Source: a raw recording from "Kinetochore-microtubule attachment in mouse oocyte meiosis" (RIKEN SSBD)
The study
The authors ask how the stability of attachments between kinetochores and spindle microtubules is controlled in meiosis I, looking at Aurora B/C kinases, the phosphatase PP2A-B56 and the stretching of bivalents.

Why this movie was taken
It is one of many recordings in a set comparing oocytes that express different green fusions. Nobody chose it for what it shows, so it may be uneventful. The oocyte expresses mNeonGreen-Nsl1, PP2A-B56ε-mNeonGreen or PP2A-B56ε-mNeonGreen-Nsl1 (Nsl1 is a kinetochore protein); which one is not recorded. Left panel: confocal fluorescence, maximum projection of 17 planes 1.5 µm apart, so depth is lost; green is the fusion, magenta is H2B-mCherry (chromosomes). Right panel: transmitted light, middle plane only. 90 frames about 10 min apart, 0 to 891.7 min; the stage at the first frame is not recorded. 0.068 µm per pixel, field 30 µm. Smoothed, gamma 0.8, one fixed contrast per channel, so a weak channel can show mostly background; bleaching uncorrected. Jumps of the whole field are probably microscope re-centring.

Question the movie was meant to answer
Where is the green fusion over time, and how do the chromosomes behave in an oocyte expressing it?

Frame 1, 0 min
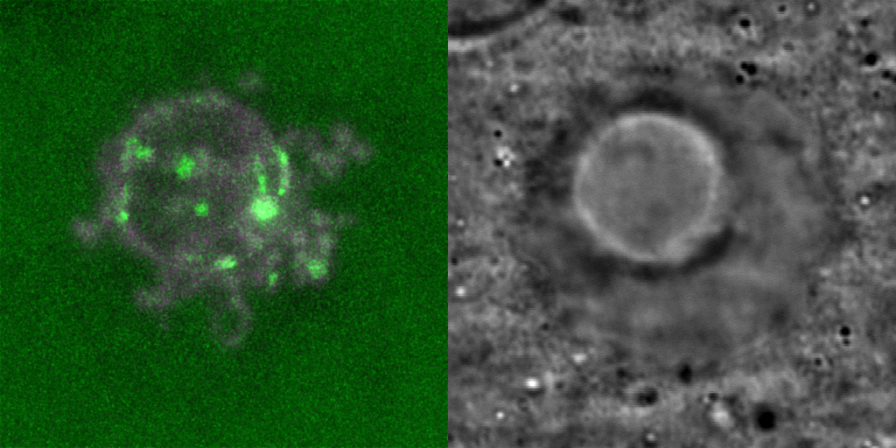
This is a fully grown mouse oocyte still in prophase I arrest, with its nucleus, the germinal vesicle, intact. In transmitted light, a smooth zone about 20 µm across excludes the granular cytoplasm and holds one large, round nucleolus, roughly 10 µm wide. H2B-mCherry outlines the nucleolus and extends from it in loops and clumps, so chromatin has gathered around it. This resembles the "surrounded nucleolus" state, which in other work marks transcriptionally quiet oocytes competent to resume meiosis.

The mNeonGreen fusion sits in discrete spots and short lines on this chromatin, many at the nucleolar edge, with one especially bright cluster. These are probably centromeres, which in mouse oocytes often group beside the nucleolus; their crowding and the projection prevent a count. Centromeric signal before any spindle exists would suit an Nsl1-containing fusion, but does not identify the construct. The diffuse signal may be unbound protein or mostly background.

If meiosis resumes, the envelope should break down, bivalents condense, and kinetochores capture microtubules. Aurora B/C destabilises attachments, while PP2A-B56 opposes it; stretching of bivalents is thought to shift that balance. Tethering B56 to Nsl1 would test whether phosphatase held at kinetochores changes attachment stability and chromosome behaviour.

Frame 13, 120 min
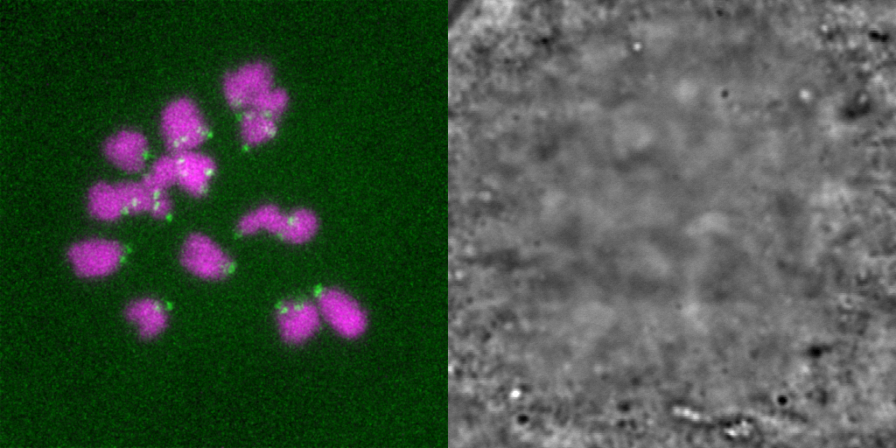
The oocyte has resumed meiosis and entered prometaphase I. At 30 min the nucleolus is still intact, but the fusion suddenly coats the chromatin and the nucleolar rim, roughly doubling its signal there. By 40 min the nuclear boundary and nucleolus are gone, and by 50 min the coat has cleared, leaving centromeric spots. Probably the envelope starts to leak by 30 min and admits fusion that binds chromatin briefly, while rising CDK1 activity completes breakdown and condensation; a cell-cycle change in the fusion's affinity for chromatin is also possible. Another oocyte of this set shows the same transient coat, so it is unlikely to be an accident of this cell.

Chromatin is compact by 60 min. From 80 to 120 min the clump opens into separate, stubby bodies, probably bivalents, though some still overlap. The centromeric clusters have resolved into small spots, often paired, at chromosome ends, as expected for kinetochores on mouse telocentric chromosomes. From about 80 min many face the middle of the group while chromosome bodies point outward, so a central, unlabelled microtubule mass is probably pushing chromosomes to its surface. Kinetochore spots brighten by more than half between 60 and 120 min while the diffuse signal falls by about a quarter; any of the three fusions could do this.

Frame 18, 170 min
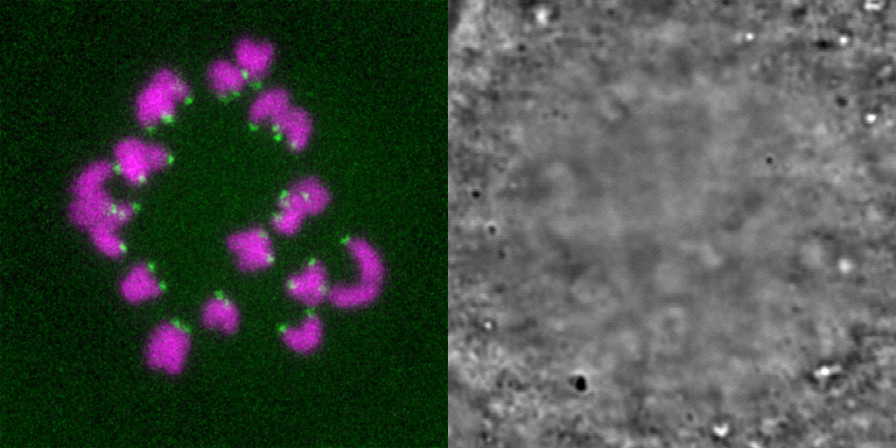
The bivalents are spreading into a ring, with most kinetochores facing inward and chromosome arms outward. Crowded groups at one side loosen, and between 140 and 170 min an almost chromosome-free centre widens. This looks like the prometaphase belt described in other mouse oocytes, where chromosomes gather around the equator of a still-round spindle before biorienting. A full spherical shell would scatter chromosomes across the centre in this projection, so the open centre favours a belt seen roughly end-on, although one or two bodies lie inside the ring. The unlabelled microtubule mass is probably growing and pushing the arms outward.

Several bivalents now change from oval to triangular, with kinetochore spots at separate inner corners, and one opens from a compact body into an arch. Homologous kinetochores are probably beginning to be drawn apart while chiasmata hold the arms together, but sustained stretching along one axis is not yet evident. Kinetochore spots brighten by roughly a fifth while the diffuse signal drops by about 30%. Bleaching cannot explain a gain, so fusion is probably still loading onto kinetochores. PP2A-B56 is known to accumulate there during mouse meiosis I (PMC7072534), but Nsl1 loading would look the same.

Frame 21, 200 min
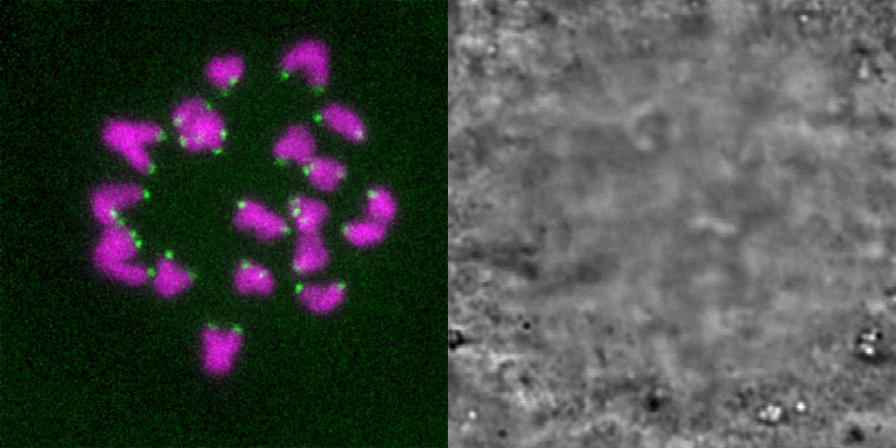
The bivalents remain in prometaphase, but tension across individual bivalents is becoming clearer. In the one just inside the ring, the kinetochores move from neighbouring corners of a squarish body at 170 min to opposite ends of a bar by 190-200 min. Their projected separation rises from roughly 1.8 to 3.3 µm. Microtubules are probably pulling homologous kinetochores apart against the chiasmata, although tilting into view could contribute.

On the crowded side of the ring, a merged group resolves into two arched bivalents by 190 min, and neighbours become V-shaped with kinetochores at inward-pointing tips. These pairs lie in differing directions, so there is no shared biorientation axis or metaphase plate yet. The opposite side of the belt loosens into more than one row, perhaps as bivalents slide over the spindle surface or the belt tilts.

The fusion stays at kinetochores with no clear change. One large body ringed by several spots is probably two overlapping bivalents.

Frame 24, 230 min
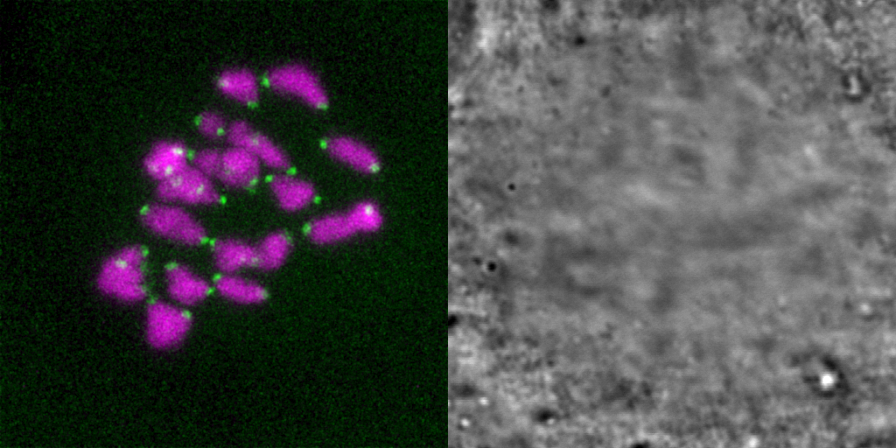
The bivalents are now biorienting along a shared axis, so the spindle has probably become bipolar. At 200 min their kinetochore pairs pointed in differing directions; by 220-230 min many bivalents lie roughly parallel as straight bars with a kinetochore at each end. The arched bivalents at the ring's edge open into rods. The bivalent inside the ring widens its projected kinetochore separation from about 3.4 to 5 µm by 220 min, and several kinetochores stand clear of the chromatin. Sustained, opposed pulling against chiasmata would explain this better than chance tilting of so many bivalents.

The open centre fills, fastest from 220 to 230 min, as bivalents on one flank move inward. The ring may be congressing toward an equator, turning toward side view, or both. Alignment is incomplete: bivalents at one end still turn both kinetochores inward. The large multi-spotted body separates into several bivalents, supporting overlap. The fusion remains at kinetochores, without clear gain or loss.

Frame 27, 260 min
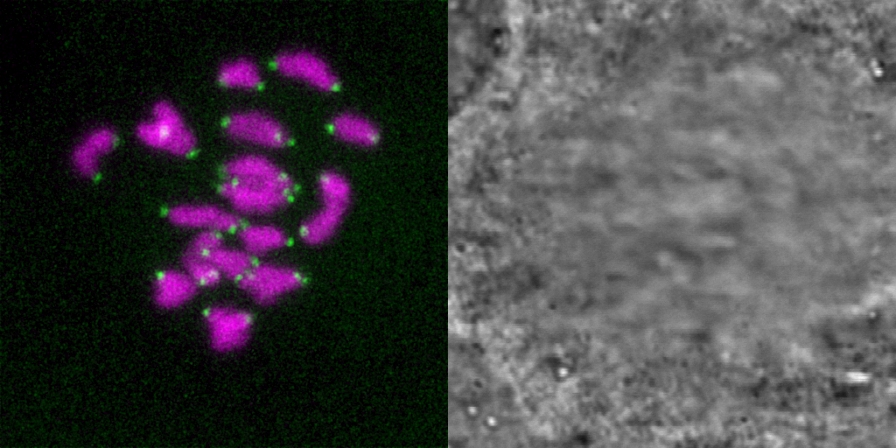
Most bivalents are aligning into a metaphase-like arrangement, while several at the edges are not yet bioriented. Between 230 and 250 min the scattered bars stack side by side with nearly parallel axes, and by 260 min central kinetochores sit mainly at opposite ends of their bivalents. In transmitted light, streaks parallel to that axis appear within the granule-free zone, clearest at 250-260 min. They are probably microtubule bundles, supporting a bipolar spindle seen largely from the side. One long central bivalent keeps its kinetochores about 4.5-5 µm apart, so tension appears sustained.

One bivalent emerges from the bright overlapping group by 240 min, moves outward toward a presumed pole by 250 min, and then comes partway back. At 260 min it is an arch, with both kinetochores facing inward. It may be attached mainly to one pole, or not stably attached. On the opposite flank, a straight bivalent bends into an arch, possibly while its attachments are rearranging. The fusion stays at kinetochores, without clear change.

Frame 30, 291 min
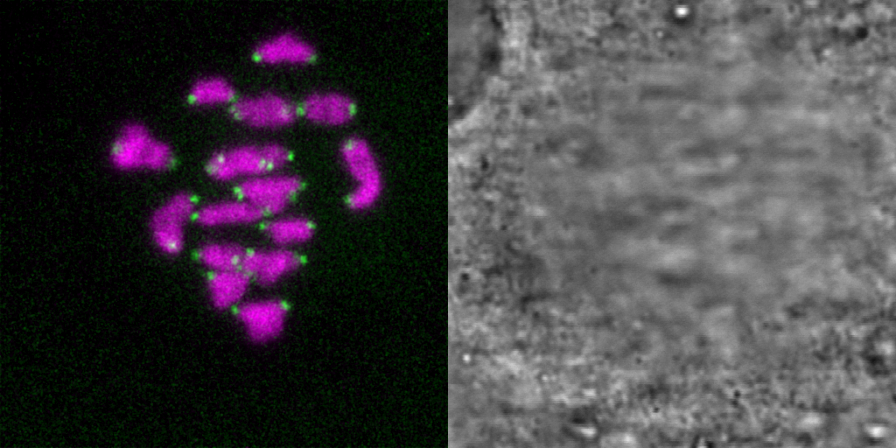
The oocyte is still in late prometaphase I: most bivalents hold biorientation, while a few keep exchanging between plate and spindle flanks. The large central body separates into two parallel bars by 271 min, and two tilted bivalents at one end of the plate turn nearly parallel to the shared axis by 281-291 min. Opposed microtubule pulling is probably straightening them.

Other attachments look unsettled. One curved bivalent in the crowded end bows out at 281 min and lies clear of the plate by 291 min, about 3-4 µm poleward relative to its neighbours. Across the plate, the arch reaches inward at 271-281 min, one kinetochore touching the aligned group, then withdraws, both kinetochores still facing the equator. Such reversals suggest attachments being released and remade, or unequal pulling. The earlier poleward arch merges with its bright neighbour, and may have re-entered the plate, but overlap hides its path.

The fusion stays at kinetochores, aligned and misaligned alike, and no homologues separate.

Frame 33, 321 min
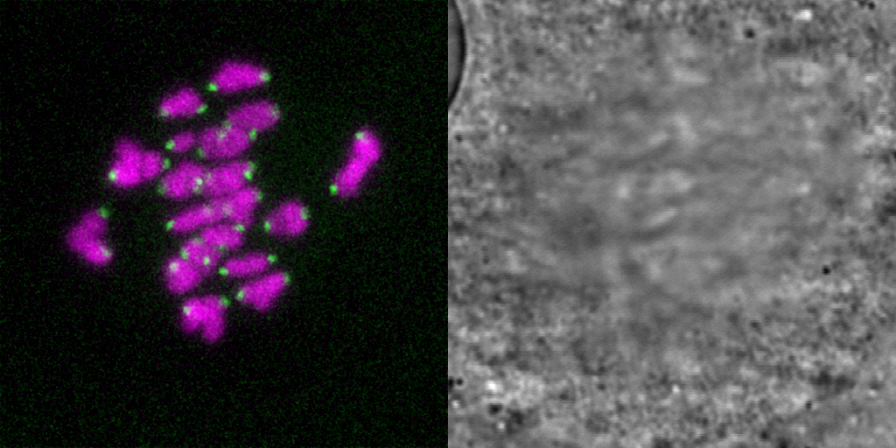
The oocyte remains in late prometaphase I, and alignment is no more complete: the plate holds, but bivalents on both flanks move farther poleward. The arch on one flank straightens into a rod by 301 min, swinging one kinetochore outward, and drifts about 2 µm farther from the plate. On the other flank, a curved bivalent backs off by a similar distance, mostly between 301 and 311 min, with both kinetochores again facing the equator by 321 min. Unequal pulling, with attachments being remade, would explain this. Its neighbour, with kinetochores at opposite ends, moves closer to the plate.

Biorientation and centring are also separable here: by 321 min a small bivalent sits apart from the aligned group, kinetochores still opposed along the spindle axis. Several central bodies appear to be staggered bivalents, so the plate is loose. Bivalents and transmitted-light streaks tilt together, suggesting slight spindle rotation. The fusion stays at kinetochores, and no homologues separate.

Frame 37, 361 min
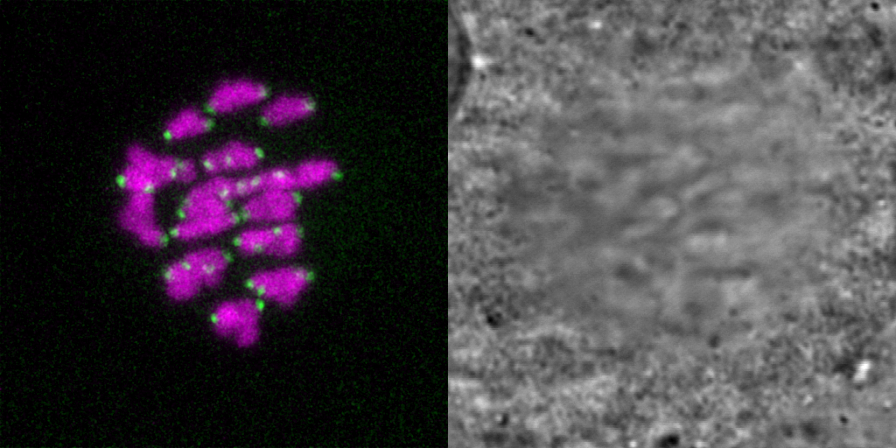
The oocyte is still in late prometaphase I, but bivalents displaced toward both poles are now being drawn back toward the equator. The strongest case is the rod on one flank. It barely moves until 331 min, bends into an arch by 341 min with its kinetochores facing the aligned group, then straightens along the spindle axis by 351 min, with its inner end inside the plate and one kinetochore at its outer tip. It probably released faulty attachments and captured the opposite pole, though overlap with a plate bivalent partly hides its inner kinetochore. By 361 min it has moved only slightly farther in.

The small bioriented outlier rejoins the group by 351 min, so centring can lag behind biorientation. On the other flank, the curved bivalent returns mostly by 341 min, yet at 361 min it again lies as an arch across the spindle axis, both kinetochores apparently facing inward, so being near the plate has not corrected it. The plate itself stays loose and staggered. The fusion persists at kinetochores, and no homologues separate.

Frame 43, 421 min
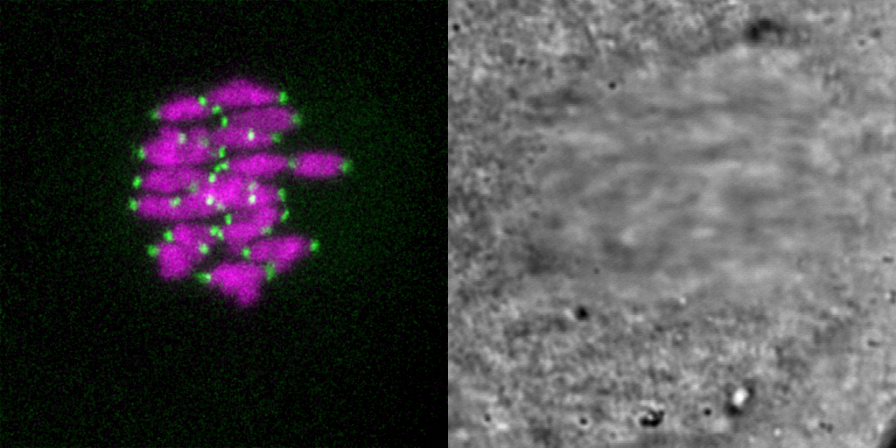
The oocyte is still in prometaphase I, but its bivalents pack more tightly and one more has biorientated. The arched bivalent turns along the spindle axis between 361 and 381 min, probably by exchanging an attachment to capture the opposite pole. It is probably the rod that jumps poleward by 391 min, some 3 µm beyond the plate edge, with a kinetochore at each end. It stays there at 401 min, then is back in the plate by 411 min, so unequal opposed pulling probably displaced it before balance returned.

On the other flank a chromosome body still projects from the plate. It has a clear kinetochore at its outer tip and, until 411 min, none at its inner end, and it holds about half the H2B signal of the rod that swung into the plate at 351 min. It is therefore probably one homologue of that bivalent, stretched outward and joined through a thinned chiasma region to its partner within the plate, though overlap hides the partner.

The chromosome group narrows across the spindle from roughly 18 to 15 µm, and bivalent axes and transmitted-light streaks turn together, consistent with a spindle that is rotating and perhaps slimming. Kinetochore spots brighten by some 20-40% at unchanged H2B signal, so fusion is probably still accumulating there. No homologues separate.

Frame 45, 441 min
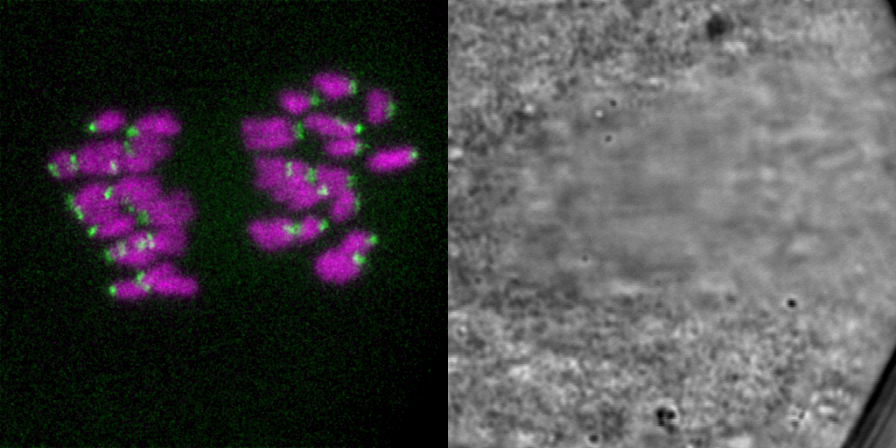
The oocyte enters anaphase I: homologous chromosomes separate between 431 and 441 min, roughly 6.5-7 h after germinal vesicle breakdown. At 431 min the bivalents are still joined, packed across the spindle equator. By 441 min two groups lie about 12.5 µm apart between centres, with a chromatin-free gap. Probably APC/C activity freed separase to cleave arm cohesin, resolving chiasmata so that opposed microtubule pulling could move homologues apart.

Kinetochores mostly lead poleward while arms trail toward the gap; closely paired spots suggest sister kinetochores still travel together. No chromatin visibly lags between the groups, although overlap prevents checking for equal numbers.

The body projecting from the plate is still there at 431 min, so anaphase did not wait for even alignment. At 441 min a rod of similar length and only slightly weaker H2B signal, with its kinetochore at the outer tip, leads the nearer group. Its H2B signal hardly drops at separation, so it was probably already a single homologue, pulled ahead of a partner in the plate; that partner cannot be traced. The fusion remains at kinetochores through separation, somewhat dimmer than at 421 min.

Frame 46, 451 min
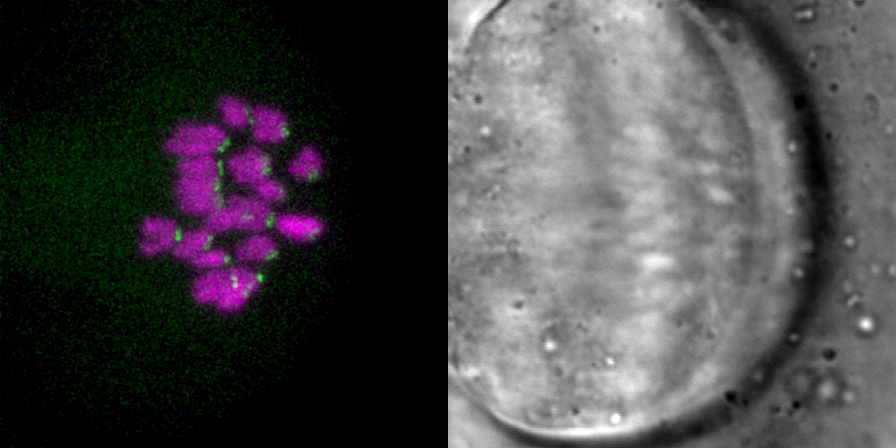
The oocyte has probably begun extruding its first polar body. The surface that ran nearly straight near the spindle at 441 min now bulges as a broad dome, over 25 µm across, curving inward at its shoulders. In other mouse oocytes, actomyosin reshapes the cortex overlying the spindle into such a bulge before a furrow pinches it off. Here the side toward the oocyte remains open, so abscission has not been shown.

One set of homologues occupies the dome. Nearly all its kinetochores face the outer surface, with arms trailing, so poleward pulling still appears to orient them. A rod still leads, as at 441 min, while one body trails by a few micrometres, so the set has not yet compacted. The field jumped with re-centring, so the partner set is probably outside it; its absence is not chromosome loss, and separation cannot be measured.

The fusion remains at kinetochores, but its spots lose about half their signal in these 10 min. The chromosomes' H2B signal per area and the diffuse fusion signal do not fall, so depth or bleaching alone is unlikely. Part of the fusion has probably left the kinetochores as anaphase proceeds.

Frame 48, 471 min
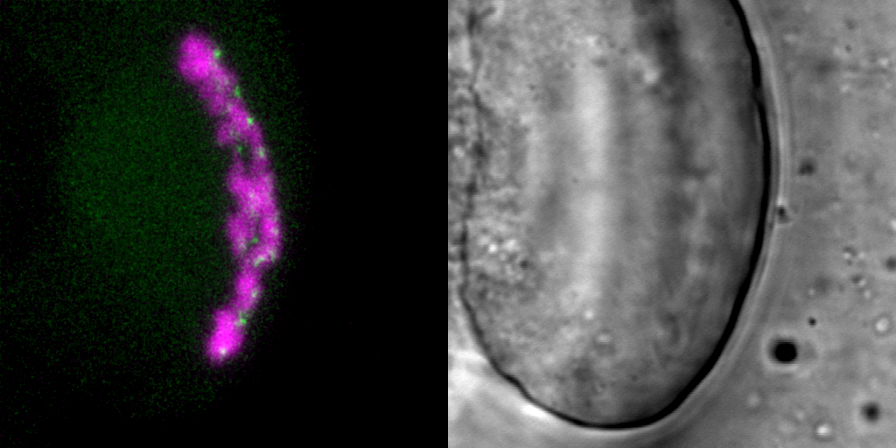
The homologue set in the dome has moved into late anaphase: its chromosomes draw level and join into one thin, curved plate. Its depth along the spindle axis falls from about 12 µm at 451 min to 6-7 µm at 461 min, while its breadth grows from about 14 to 21 µm by 471 min. The leading rod is absorbed first; the trailing body still lags at 461 min, kinetochore facing poleward, then joins the plate, so that lag was temporary. Shortening kinetochore fibres probably bring the chromosomes to a broad, acentrosomal pole. The plate curves like the nearby surface, so cortical shape may also mould it.

A boundary now appears on the dome's oocyte side, probably a deepening furrow marking off an unusually large polar body, over 28 µm long and about 20 µm wide. Closure is unproven. The fusion remains in weak kinetochore spots, mostly along the plate's outer face; the partner set is still unseen.

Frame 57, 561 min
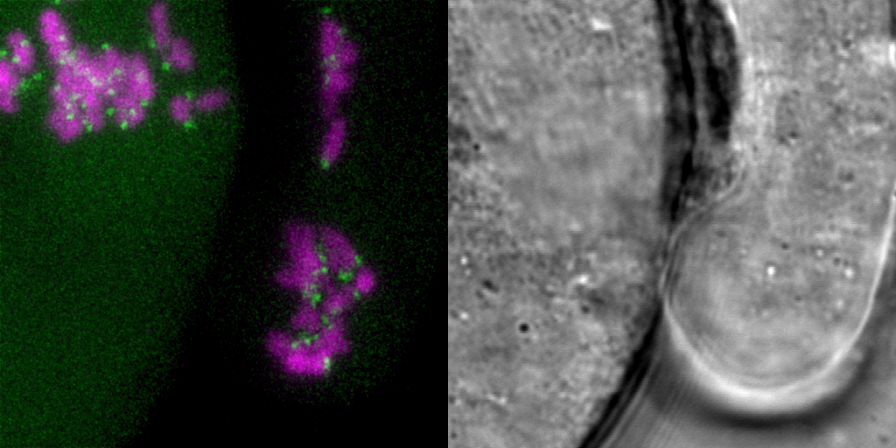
The oocyte has probably moved into meiosis II without an interphase, while its first polar body becomes a distinct cell. By 531-541 min a double boundary runs between them, and at 561 min a gap free of diffuse fusion signal separates their cytoplasm; part of the interface is outside view, so abscission remains unproven.

In the polar body, the plate opens at 481-501 min into two linked strands, so it was probably a ring or sheet seen edge-on that is now tilting. It then bends, and between 531 and 561 min loosens into separate clumps, some with kinetochores facing inward. Loss of the anaphase spindle, perhaps with new microtubules reorganising kinetochores, could explain this.

The partner set returns to view in the oocyte, still condensed: a dense group with several outlying chromosomes, not yet a plate, suggesting early prometaphase II. Many fusion spots mark its kinetochores. The oocyte's brighter diffuse signal may reflect more unbound fusion or greater thickness.

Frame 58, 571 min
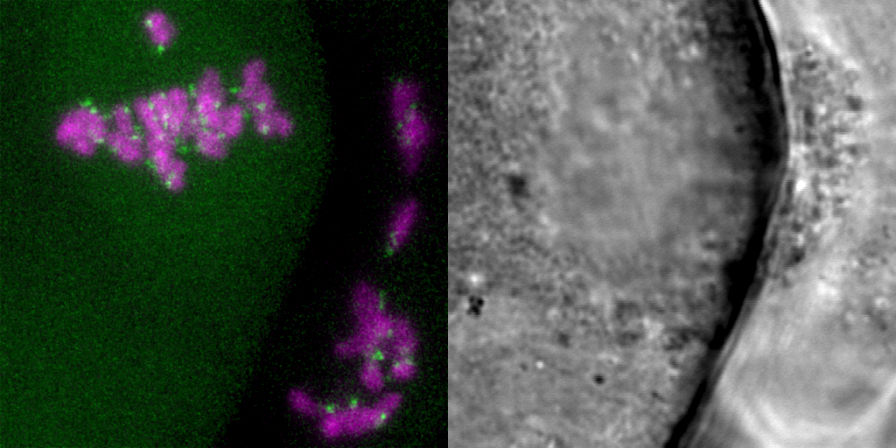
The oocyte's chromosomes are gathering into a loose band, consistent with congression in prometaphase II. The dense group and scattered neighbours of 561 min now form an uneven row about 16 µm long, and the two chromosomes that lay off it toward the cortex have probably joined its near end. Its long axis points toward the cortex, so if it becomes a plate, the spindle would lie roughly parallel to the surface, as in other mouse MII oocytes. Kinetochore spots are scattered through the band and no shared sister axis is clear, so biorientation is not shown. One chromosome remains several micrometres off the band; re-centring probably brought it into view, so it need not have just moved away.

In the polar body, chromatin keeps dispersing: a curved row splits from the lower cluster, with most kinetochores facing inward, and the gap between the upper two clumps widens. Some local microtubule pulling is possible, but passive loosening fits too. The fusion persists at kinetochores in both cells.

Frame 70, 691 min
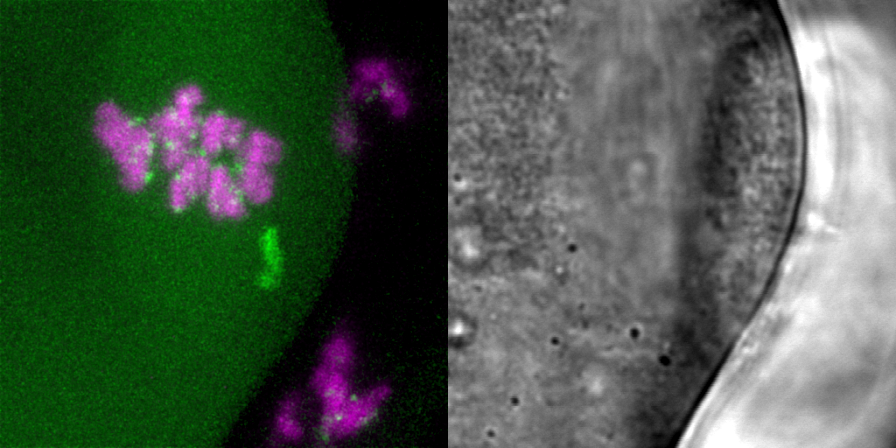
The oocyte is holding a loose metaphase-II-like arrangement. The lone chromosome seems to have joined the main group by 611 min, and the group forms its neatest row at 631 min before loosening into clusters. It shortens from about 16 to 12.5 µm yet stays several micrometres deep, so chromosomes are probably still adjusting attachments. Faint transmitted-light streaks cross the row and run roughly along the oocyte surface, supporting a spindle parallel to the cortex. No sister chromatids separate.

The fusion also appears away from chromosomes. A rod without H2B, 4-5 µm long, is first faintly visible at 641 min beside the cortex facing the polar body, and brightens through 691 min with one dip at 671 min. It keeps pace along the surface with the polar-body chromatin rather than with the oocyte's chromosomes. It is probably a midbody remnant entering the imaged depth: in two other oocytes of this set, a bright fusion body appears between the separating homologues or the two cells and then stays at the polar-body boundary. In one it condenses from patches on the anaphase midzone. PP2A-B56 acts at the anaphase central spindle in other cells (PMC7108865). A cytoplasmic aggregate remains possible, as no midzone signal was seen here. Kinetochore spots persist.

Polar-body chromatin stays condensed while its clumps shift, partly out of view.

